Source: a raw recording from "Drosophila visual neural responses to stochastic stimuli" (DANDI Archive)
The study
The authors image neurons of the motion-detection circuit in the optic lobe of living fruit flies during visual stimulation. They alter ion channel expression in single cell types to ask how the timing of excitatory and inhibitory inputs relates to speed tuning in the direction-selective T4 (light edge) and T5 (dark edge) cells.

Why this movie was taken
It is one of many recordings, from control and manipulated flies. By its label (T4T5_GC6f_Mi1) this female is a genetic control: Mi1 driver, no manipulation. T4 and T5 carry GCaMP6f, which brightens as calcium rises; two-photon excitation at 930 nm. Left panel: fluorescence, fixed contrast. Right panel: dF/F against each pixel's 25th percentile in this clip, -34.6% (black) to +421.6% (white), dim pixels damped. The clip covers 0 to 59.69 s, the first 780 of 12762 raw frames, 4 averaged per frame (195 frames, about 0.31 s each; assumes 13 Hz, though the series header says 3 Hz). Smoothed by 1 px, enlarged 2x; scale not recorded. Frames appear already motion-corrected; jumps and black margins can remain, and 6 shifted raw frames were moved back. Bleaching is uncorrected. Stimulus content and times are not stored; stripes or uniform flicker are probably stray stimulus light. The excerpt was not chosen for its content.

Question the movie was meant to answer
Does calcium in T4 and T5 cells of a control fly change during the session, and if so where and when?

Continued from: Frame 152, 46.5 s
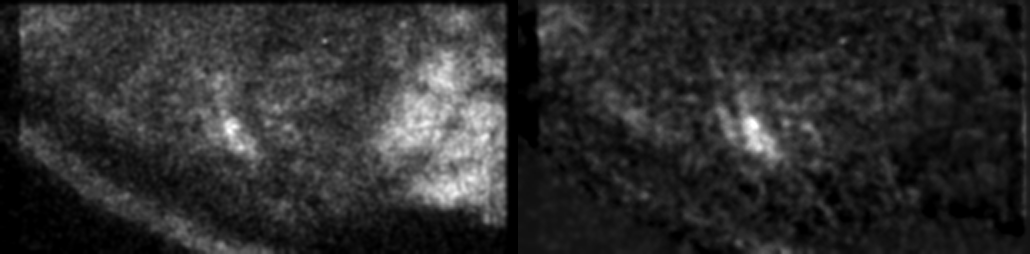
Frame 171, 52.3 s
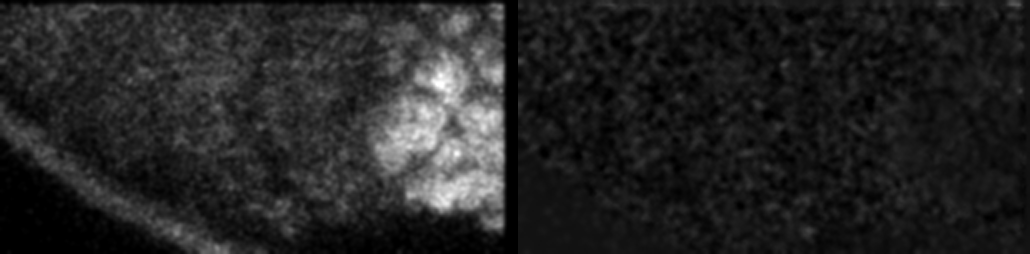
T4/T5 calcium completes its sweep at the tissue edge between band and mass, then the fourth bout ends and the plane returns to rest. By 47.4 s the mid-neuropil cluster is gone and a dimmer group of beads stands above baseline near that edge, trailed by a faint strip. The third bout ended in this same gap, whereas the first two began there, so the bouts form two pairs with opposite directions across the same retinotopic map. Within each pair the display first brightened and then darkened: the unlabelled dark areas fall back to their lowest level by about 50 s.

A weak strip persists at 48.3 s and only traces remain at 49.2 s, consistent with calcium being cleared once drive stops. However, a curved dark line divides the neuropil over these seconds and blurs away as the mass regains its rounded lobes by 52.3 s. The tissue is therefore settling to a different depth, and the weak strip may partly be exposed structure, perhaps a layer border. From 50.5 s only noise-scale speckle remains, and the mass shows no response in this bout.

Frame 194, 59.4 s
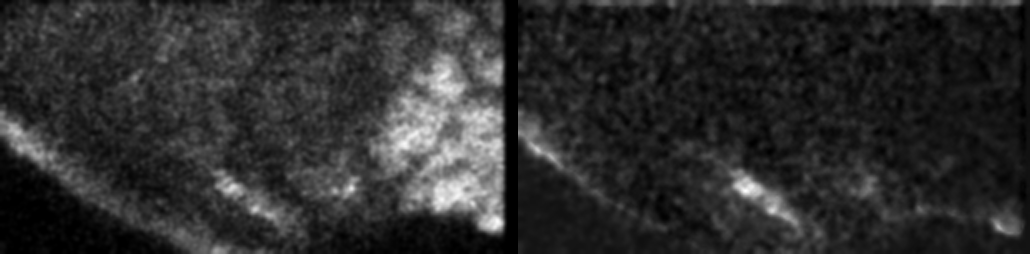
T4/T5 processes begin a fifth bout, about 11-12 s after the fourth, and its opening closely matches the first. The neuropil stays at rest through 56.3 s; from 56.6 s an arc of neurites rises well away from the mass, is clear by 56.9 s and peaks at 57.5-57.8 s. From 58.8 s a strip lights up in the gap between band and mass. By 59.4 s the arc is nearly gone, and the beaded strip is strongly active, with a weaker spot nearer the mass. Arc, then strip a little over two seconds later, in the same places, is the first bout again, so the stimulus sequence has probably returned to its start.

Stray light in the unlabelled dark areas climbs again from about 57 s, and the marginal band responds again: its middle doubles by 57.5 s and its far end more than doubles by 58.8 s. The band has now risen each time the display brightened and stayed silent each time it darkened, which is how T4 dendrites should behave.

The mass's clefts reshape by 54.8 s while the neuropil stays quiet, so that movement alone did not light up neurites. By 59.4 s the clefts blur, and the mass's border line and corner spot fit displacement, but the band's rise across its width does not.

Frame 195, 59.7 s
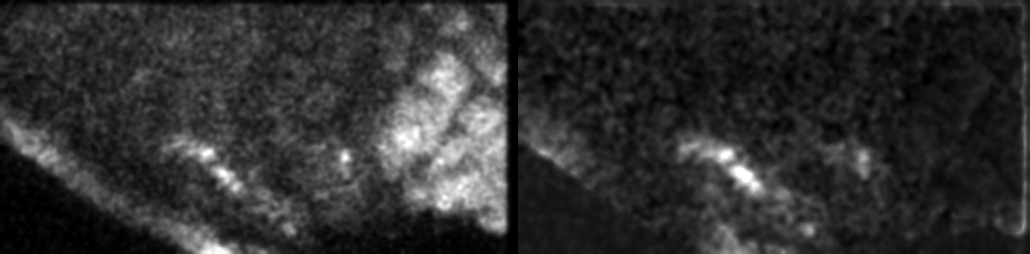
T4/T5 calcium strengthens in the strip and its active stretch moves away from the mass, repeating what the first bout did around 11.4-11.7 s. Two or three bright beads now lead into a dimmer arm at the far end, while the stretch that was active 0.3 s earlier fades to a weak tail. Successive recruitment of retinotopic terminals, with those just passed clearing calcium, would explain this.

The spot nearer the mass shifts in a broadly similar direction, as a parallel layer would, and the mass barely moves. The marginal band's lower end starts to brighten just as it did at 11.7 s, so arc, band and strip all recur 48 s after their first appearance, to within a frame or so. Timing this exact fits a programmed stimulus better than body movement.

The clip therefore shows five bouts, about 11-13 s apart. The first, second and fifth sweep one strip of terminals outward from the gap; the third and fourth sweep neighbouring strips back toward it. The band joins only in the first, third and fifth, when the display probably brightens. This is the pattern expected of T4 and T5 terminals in direction-specific layers, with T4 dendrites in the band. The mass stays almost flat, apart from a slow rise in one small lobe and weaker changes nearby during the third bout.

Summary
T4 and T5 compute motion direction from spatially offset, differently timed inputs, and GCaMP6f reports the resulting calcium. Apart from a brief band response at 0.3-0.6 s, the cells rested until about 8 s. They then responded in five bouts, beginning near 8.3, 20.9, 32.0, 45.2 and 56.6 s; the last was still under way at the end. Each bout contained a sweep that crossed the neuropil in about 2-2.5 s at a steady pace, as terminals in a retinotopic map would if an edge passed their receptive fields. In the first, second and fifth bouts the sweep ran along one strip, away from the gap between mass and band. In the third and fourth it ran the opposite way through neighbouring, parallel strips. These strips are probably lobula plate layers with opposite preferred directions. Stray light in unlabelled areas rose with bouts one, three and five and fell with two and four. The band responded only in the rising bouts, as a sheet of T4 dendrites should, so the other two were probably carried by T5. Between bouts the cells were nearly quiet, even under a steadily bright display. The mass, probably cell bodies, changed little.

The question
Yes. Calcium changes strongly and repeatedly, in two places: strips of terminals in the neuropil between mass and band, and the band itself. The frames at 11.7, 23.1, 34.5, 46.2 and 59.7 s show terminals at successive points of each sweep; 12.3 and 33.8 s show the band active, and 23.1 and 46.2 s show it silent; 7.7 and 43.4 s show rest. Movement of the tissue was several times smaller than the advance of the sweeps and left the band's width unchanged, so it cannot explain them, although it distorts some fine detail. The stimulus is inferred from stray light, not recorded. The mix of T4 and T5 is inferred from polarity, and the anatomy from shape and behaviour. One control fly cannot establish normal speed tuning.

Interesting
1. The sequence repeats after 48 s: bright then dark edges one way, bright then dark edges the other way. Two other control flies show the same cycle of stray light, with bouts at similar times, and one of them has sweeps that reverse in the same pairs. I am confident that the drive was a programmed stimulus, less so of its exact form; the stimulus log would settle it.

2. The band separates the polarities: strongly active in bouts one, three and five, silent in two and four, although bouts one and two used the same strip. This is good evidence that it holds T4 dendrites in the medulla. A T4-only driver would test it.

3. One small rounded lobe of the mass rose by about a third from 32.6 to about 39 s, outlasting the terminals. It may be a single responding cell body. Confidence is moderate, because focus also changed at onset. A nuclear marker and a calcium-independent red reference would test it.

